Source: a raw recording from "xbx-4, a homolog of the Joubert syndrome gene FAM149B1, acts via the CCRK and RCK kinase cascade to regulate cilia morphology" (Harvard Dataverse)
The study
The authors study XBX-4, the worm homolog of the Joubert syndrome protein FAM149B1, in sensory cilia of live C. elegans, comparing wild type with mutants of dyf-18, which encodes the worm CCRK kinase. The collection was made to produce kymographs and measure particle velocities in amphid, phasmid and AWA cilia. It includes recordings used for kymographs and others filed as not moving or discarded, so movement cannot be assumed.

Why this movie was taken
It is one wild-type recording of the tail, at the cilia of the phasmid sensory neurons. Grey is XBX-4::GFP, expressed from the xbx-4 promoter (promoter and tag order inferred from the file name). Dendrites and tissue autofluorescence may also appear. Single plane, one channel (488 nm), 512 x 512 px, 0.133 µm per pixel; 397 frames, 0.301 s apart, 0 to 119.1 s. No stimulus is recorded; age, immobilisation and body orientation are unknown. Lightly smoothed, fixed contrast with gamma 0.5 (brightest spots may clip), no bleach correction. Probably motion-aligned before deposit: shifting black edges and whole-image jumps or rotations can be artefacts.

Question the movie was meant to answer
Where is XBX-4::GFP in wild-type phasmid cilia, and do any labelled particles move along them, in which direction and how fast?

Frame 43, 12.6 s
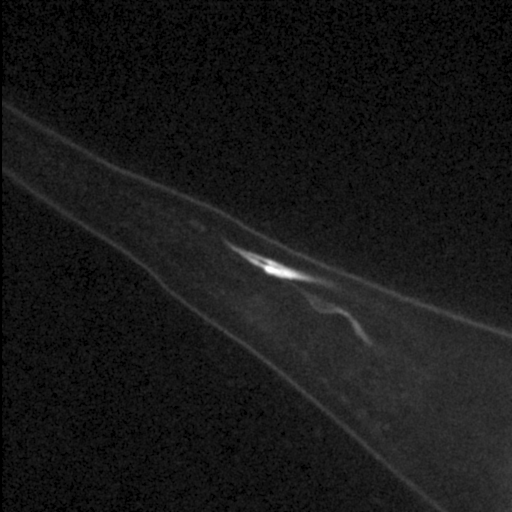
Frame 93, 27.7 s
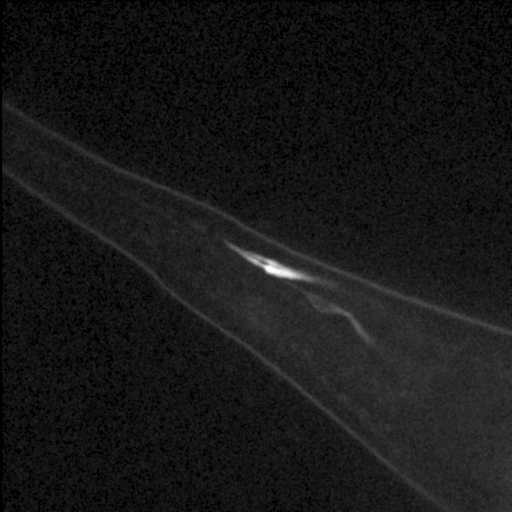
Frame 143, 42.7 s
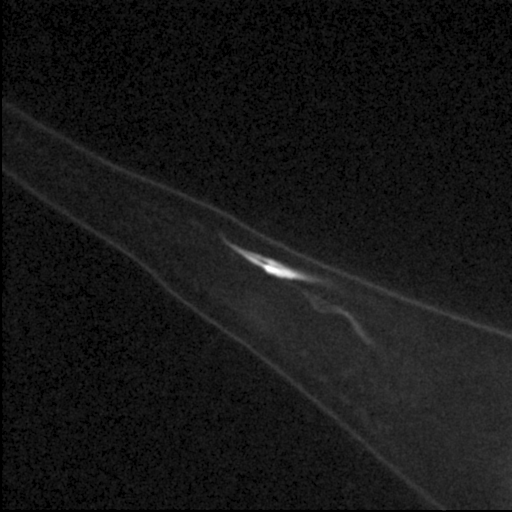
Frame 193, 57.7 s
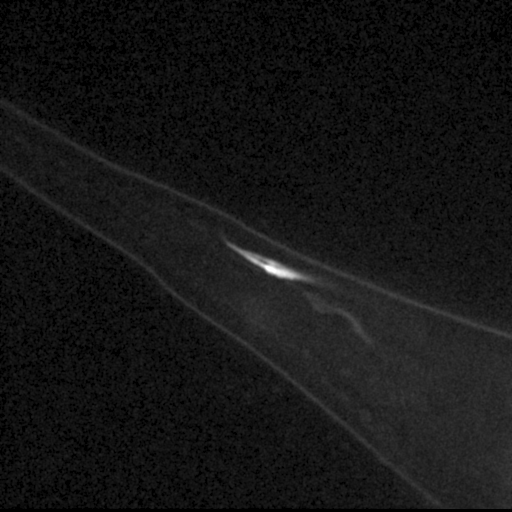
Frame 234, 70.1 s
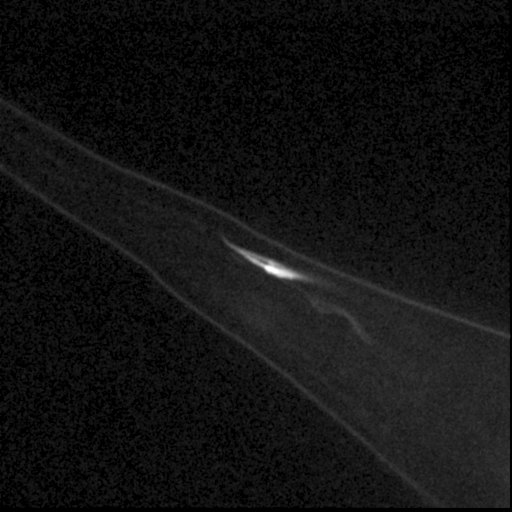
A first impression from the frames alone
XBX-4::GFP moves tipward at intraflagellar transport-like speed, as weak pulses on a large resident pool. The kymograph measurements in the notes show repeated tipward brightenings at about 0.9 to 1.4 µm/s beyond the base, for example at 3.5 to 8 s, 70 to 73 s and 76 to 79.5 s. Control lines along the wavy process and tissue show no preferred direction. The pulses are only 3 to 16% above the resident protein and cannot be seen in the contact sheets. The speeds match published kinesin-2 transport, so it is an inference that XBX-4 travels with trains. The small pulse size suggests that most ciliary XBX-4 is not on a visible train at any moment: it may be anchored, diffusing, or spread over many overlapping trains. An FAM149B1 homolog that is partly train-borne and mostly resident would bear on whether it acts as cargo, regulator or structural protein.

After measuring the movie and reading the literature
Weak tipward pulses of XBX-4 in tail cilia
In one worm tail, one faint brightening of the cilia protein XBX-4 clearly travels from base to tip at about the speed of the cilium's known transport system, but two other reported pulses were not convincing and the five other movies opened gave no clear repeat.

Phasmid cilia are the sensory endings in the worm's tail. Protein moves along such cilia on intraflagellar transport trains, driven tipward by kinesin-2 motors. The claim needs a second train marker, motor mutants, photobleaching or free GFP. None is available in this one-channel dataset, so the mechanism is untested. The test I could run, repetition, gave 0 clear repeats in 5 other movies.

In this movie, kymographs along the two strands show a weak preference for tipward movement, peaking near 1.0 µm/s in one and 0.7 in the other. The correlation, 0.052 and 0.053, exceeds all 40 surrogates and is near zero in tissue and cuticle; simulated rigid jitter does not reach it. The speed band was chosen after seeing the peak.

One of three named pulses is convincing: between about 2.7 and 8 s it runs outward at 0.9-1.0 µm/s, 7-9% above local brightness, ranking first among full-length lines in both strands, mainly on the upper strand. The other two leave only short segments.

Several results count against the reading. The excess is uneven, and the upper strand alone shows none proximally. The dendrite also leans tipward. In the lower strand faster short lines outscore the pulse. Elsewhere tipward exceeds baseward in only 4 of 8 usable strands, and the strongest baseward line passes its limit in 5 of 7, the tipward one in 2. A baseward component appears here too, but a non-ciliary process scores similarly, so I do not claim it.

Processing could contribute. The movie was smoothed, gamma-coded, clipped at the base and probably aligned; my kymographs average across the strand and divide by a running mean. These steps do not explain an outward streak under rigid jitter, but a single plane cannot exclude rocking through focus, and fluctuations are as large as the pulses.

The most likely explanation is ordinary transport of some XBX-4, for this one animal. Speeds match DYF-11, an established train protein, at 0.74 and 1.15 µm/s, and the channel OCR-2 in phasmid cilia. The large resident pool is not shown: overlapping trains, diffusion and blur also give low contrast. OCR-2, mostly diffusive with a small directed part, already offers a precedent for that picture.

The source paper could not be opened, but its deposit contains kymographs and velocities of XBX-4::GFP movement in phasmid cilia. The core finding is therefore the authors' own, and nothing beyond it is established here. Interest is low.

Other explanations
(1) Noise and chance lines, about 22%. FOR: strand noise equals pulse size; two of three named events fail; baseward lines elsewhere are as strong; band chosen after the peak was seen. AGAINST: correlation and top event exceed surrogates, with no baseward full-length line doing so in this movie.
(2) Tissue motion, focus rocking or alignment error, about 13%. FOR: residual shifts up to 1.26 px and a focus-like jump near 84 s in the dendrite kymograph; the 2.7 s event appears in both strands at once; the dendrite leans tipward. AGAINST: rigid jitter synthetics do not reach the signal; a line wide enough for both strands keeps the event (score 1.53, 1.0 µm/s). Non-rigid or axial rocking was not excluded.
(3) All signal on dense overlapping trains rather than a resident pool: not separable here.
(4) Free diffusion only: would not favour one direction, but may describe most of the protein.

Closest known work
Nearest opened: PMC2268012, passages read: DYF-11::GFP moves both ways in amphid and phasmid cilia, at 0.74 and 1.15 µm/s (amphid); same speeds, different protein, dependence on the transport machinery tested there. Left as new: only that XBX-4 shows such speeds, which the source deposit already covers.
PMC8692433, not openable: same protein, cilia and data; its deposit describes movement and velocities; pulse contrast unknown.
PMC9300729, passages read: OCR-2 in phasmid cilia is mostly diffusive (84%) with a 16% directed part at train-like anterograde speeds; single molecules of a membrane channel.
PMC11043347, passages read: single-molecule entry of motors, dynein and tubulin on trains in phasmid cilia; no XBX-4 passage seen.
PMC13126320, passages read: xbx-4 behaviour; no XBX-4 movement in those passages.
PMC9391949, passages read: XBX-4 regulates DYF-18; no movement data in those passages.

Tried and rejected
Retrograde transport as a second finding: dropped, because the wavy process scores similarly and the lower proximal strand does not. Treating the strands as two replicates: rejected, because they merge distally. A wild type versus dyf-18 comparison: rejected, since neither genotype gave consistent results. Fourier-split kymographs: not used, since the filter makes streaks from noise. The first run failed on a function argument, and a check returned no output; both were rewritten. Bleaching: the ciliary region held 0.91 of its starting signal while the base fell to 0.67 and wavy process to 0.54; resupply, drift and focus were not separated, so not claimed. Saturation: at most 45 pixels at 255 in a frame, 46-62 at 250 or more, so pulses at the base may be hidden. Common-mode removal: full-length scores in the 0.6-1.2 µm/s band are similar without it.

